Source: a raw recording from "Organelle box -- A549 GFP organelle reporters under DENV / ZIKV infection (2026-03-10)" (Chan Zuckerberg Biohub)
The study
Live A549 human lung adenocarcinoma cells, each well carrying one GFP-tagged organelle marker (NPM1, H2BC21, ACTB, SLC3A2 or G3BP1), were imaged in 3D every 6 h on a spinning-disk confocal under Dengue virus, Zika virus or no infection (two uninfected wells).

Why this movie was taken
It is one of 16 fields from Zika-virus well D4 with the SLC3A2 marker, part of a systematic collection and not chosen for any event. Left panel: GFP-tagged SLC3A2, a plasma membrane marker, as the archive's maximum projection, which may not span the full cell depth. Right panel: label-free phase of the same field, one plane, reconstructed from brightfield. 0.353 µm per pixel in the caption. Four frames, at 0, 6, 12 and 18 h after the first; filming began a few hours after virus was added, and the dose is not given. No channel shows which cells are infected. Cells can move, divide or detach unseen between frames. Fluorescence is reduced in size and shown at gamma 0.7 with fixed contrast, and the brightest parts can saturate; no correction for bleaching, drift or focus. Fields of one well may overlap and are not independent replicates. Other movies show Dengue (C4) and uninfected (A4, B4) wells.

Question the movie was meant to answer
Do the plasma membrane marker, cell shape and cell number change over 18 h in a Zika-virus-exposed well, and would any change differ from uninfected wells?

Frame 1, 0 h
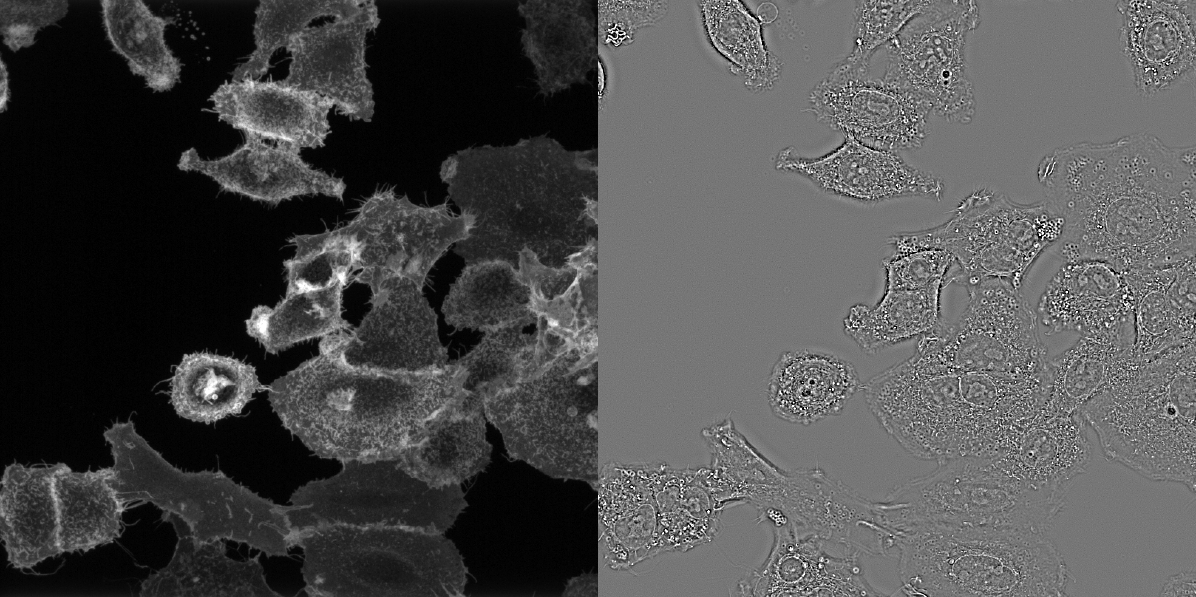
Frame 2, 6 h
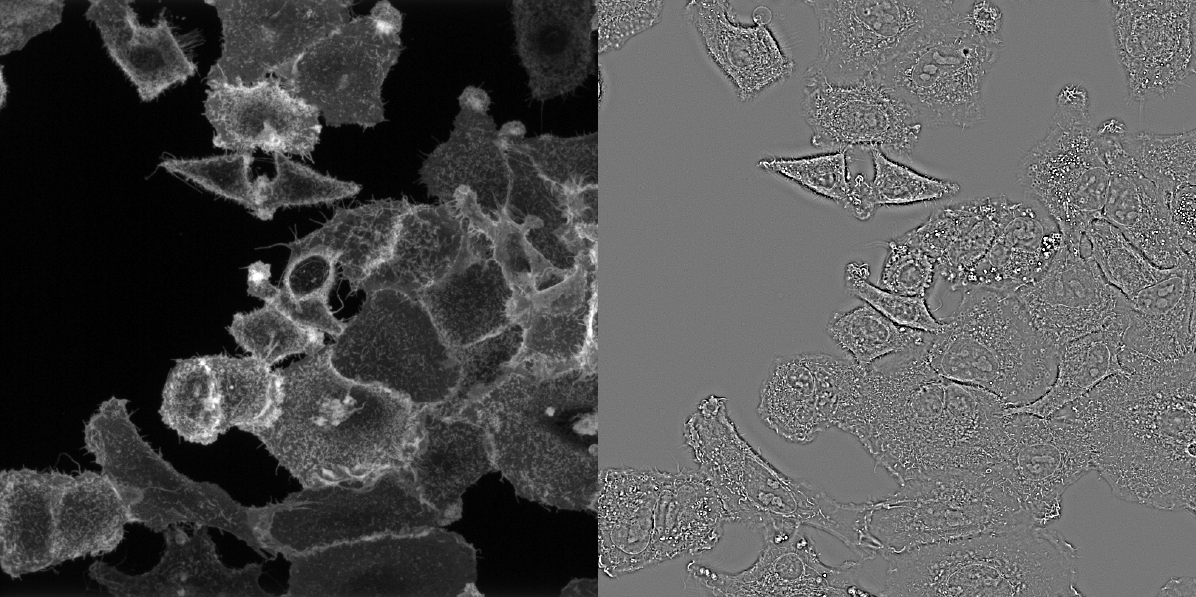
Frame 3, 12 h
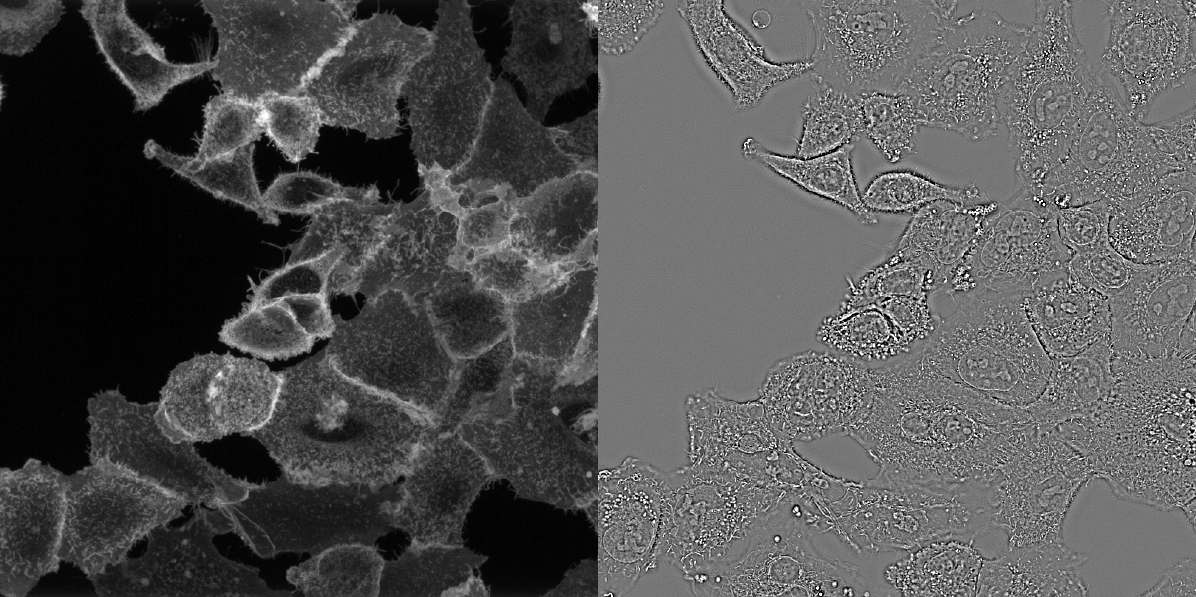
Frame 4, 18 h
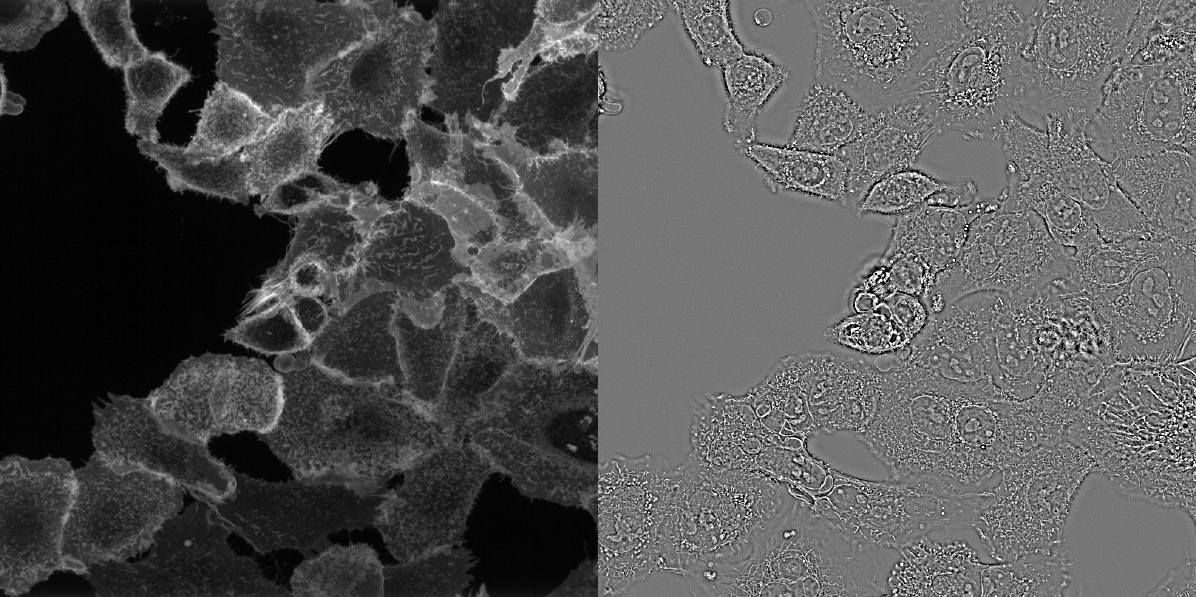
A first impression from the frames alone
Clear, membrane-lined spaces appear late beside the compact pair, mostly without SLC3A2 on their rims. Seen: at 18 h several clear round-to-lobed spaces line this border. They were not evident at 0 or 6 h and not clear at 12 h, and most have no SLC3A2 ring. Inference: a vacuole made by macropinocytosis or surface infolding would be expected to carry some of this surface protein. A missing ring therefore leans toward ER or another internal membrane, or toward fluid trapped between cells at a different height from the projected planes. Established from the notes: Zika drives ER-derived vacuolation in several other cell types, and similar structures were recorded in another Zika field but not in three uninfected fields at 18 h. Nothing here shows that these cells are infected.

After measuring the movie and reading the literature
Clear pockets where crowded Zika-well cells meet
By 18 h about six clear, outlined pockets, 2.5–5 µm across, were seen at one place where cells press together in a Zika-exposed well; they look more like gaps and overlaps between cells than virus-made bubbles, but the images cannot settle which.

The deciding test, whether these spaces lie inside or between cells, needs the z-stack and could not be run. ER, fluid-uptake and infection markers are also lacking, so cause and mechanism are untested.

What is seen: at 18 h, one site in one field has six clear, sharply outlined spaces, about 2.5–5 µm wide, where the compact pair meets the cells below. At 0 h the cells were apart and at 6 h nothing similar was visible. At 12 h a ringed body and a clear oval were already there, so onset was partly earlier than reported.

The first reader's narrow statement holds: 0 of 5 measurable rims carries SLC3A2 at the contrast of the two measurable controls (ratios 0.63–1.20 against 1.29 and 1.47). The inference toward an internal membrane does not follow. In line profiles, 3 of 6 spaces coincide with or abut SLC3A2-bright cell borders. A further test asked whether the centres lie near SLC3A2 ridges. In the two settings that detect a known border they do, at 3.7 and 4.7 px against 9.3 and 10.2 px locally, p 0.023 and 0.057. Four of 6 lie within 5.4 px in both. Six other settings missed that border and do not count; two of them gave no association. The six spaces form one chain, so these p values are optimistic.

The best account is pockets and overlaps between crowded cells, about 50%, lowered from my first estimate because A and B, 2 of 6, are not tied to a border and may be nuclear lobes, micronuclei or vacuoles. GFP inside is well above medium, so none is a full-depth hole. Projection could hide rims or fill gaps, and a single phase plane could sharpen or hide them, including part of the late onset.

Virus-driven ER vacuoles remain possible, about 12%. The nearest opened paper, PMC9555206, shows vacuoles in Zika-infected neural progenitors at 9 and 16 h; PMC7508361 shows them in myoblasts. What is left as new is only the location at one A549 contact zone. The chain was found in 0 of 5 other movies, including two further Zika fields. Another Zika field and a Dengue field had other clear spaces; the two uninfected fields had clefts and a ringed body. Uninfected cover was lower than in the main field, though not than in every Zika field, and automated counting missed 4 of 6 known spaces, so no link to virus can be claimed. The record reports nothing of this. One look at the z-stack would settle it.

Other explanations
1. Mixed objects: some are nuclear lobes, micronuclei or nuclear folds (A, B touch the outline of an apparent lobed nucleus), others gaps. About 20%. For: A and B, 2 of 6, are farthest from SLC3A2 ridges in the stricter-scale setting; similar ringed bodies in uninfected B4_13 and DENV_0. Against: no DNA marker or nucleolus identifies them.

2. Macropinosomes or infolded surface. About 12%. For: E in an SLC3A2 band, A beside loop-like GFP texture. Against: 0 of 5 measurable rims reach control contrast; uptake untested.

3. Zika-driven ER-derived vacuoles. About 12%. For: known in other cells; B unmarked. Against: six spaces at one contact, angular shapes, other cells in the field not filled with vacuoles. No ER or infection marker, so untested.

4. Phase reconstruction or focal-plane effect as the whole cause. About 6%. Outlines sharpen between 12 and 18 h, so part of the late onset may be focus; GFP borders at C, E, F argue that some structure is real.

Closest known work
Nearest opened: PMC9555206 (passages): Zika-infected neural progenitors have membrane-delimited vacuoles at 9 and 16 h, more at 72 h. Same: Zika, clear compartments, similar hours. Differs: known infection, electron microscopy, not tied to cell contacts.
PMC7508361 (passages): strong vacuolization with ER membrane changes in infected primary myoblasts at 48 h; cites Monel et al. 2017 (PMC5470047, NOT opened).
PMC6971992 (review, passages): ER-derived vacuolation and paraptosis-like death.
PMC9431523 (passages): Zika effects in A549 by impedance and light microscopy; no vacuole passage returned.
PMC9228372 (abstract only): flavivirus NS1 disassembles endothelial junctions; a possible route to gaps, untested here.
PMC8396467 (abstract only): stretch-induced gaps between endothelial cells.
Left as new: only the location at one contact zone in A549, with unproven identity.

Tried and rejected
First closed-contour detector found nothing, even the visible spaces: discarded. A looser one found 2 of 6 (A, E) plus frame edges, debris and ruffles: its 18 h counts (ZIKV_1 4, ZIKV_0 4, ZIKV_2 2, DENV_0 2, uninfected 0 and 1) are not used. Hand-polygon rims did not sit tightly on the rims: inconclusive. Rim ratios used few pixels. Distance test: 6 of 8 settings missed the known pair border and are not used. ZIKV_5 and the other uninfected and Dengue fields were not opened (five-movie limit).

Could processing produce it? Projection can hide a rim or fill a gap with GFP from above or below; the single reconstructed, high-contrast phase plane can sharpen an edge or hide a space that is out of focus; four frames 6 h apart cannot time onset.

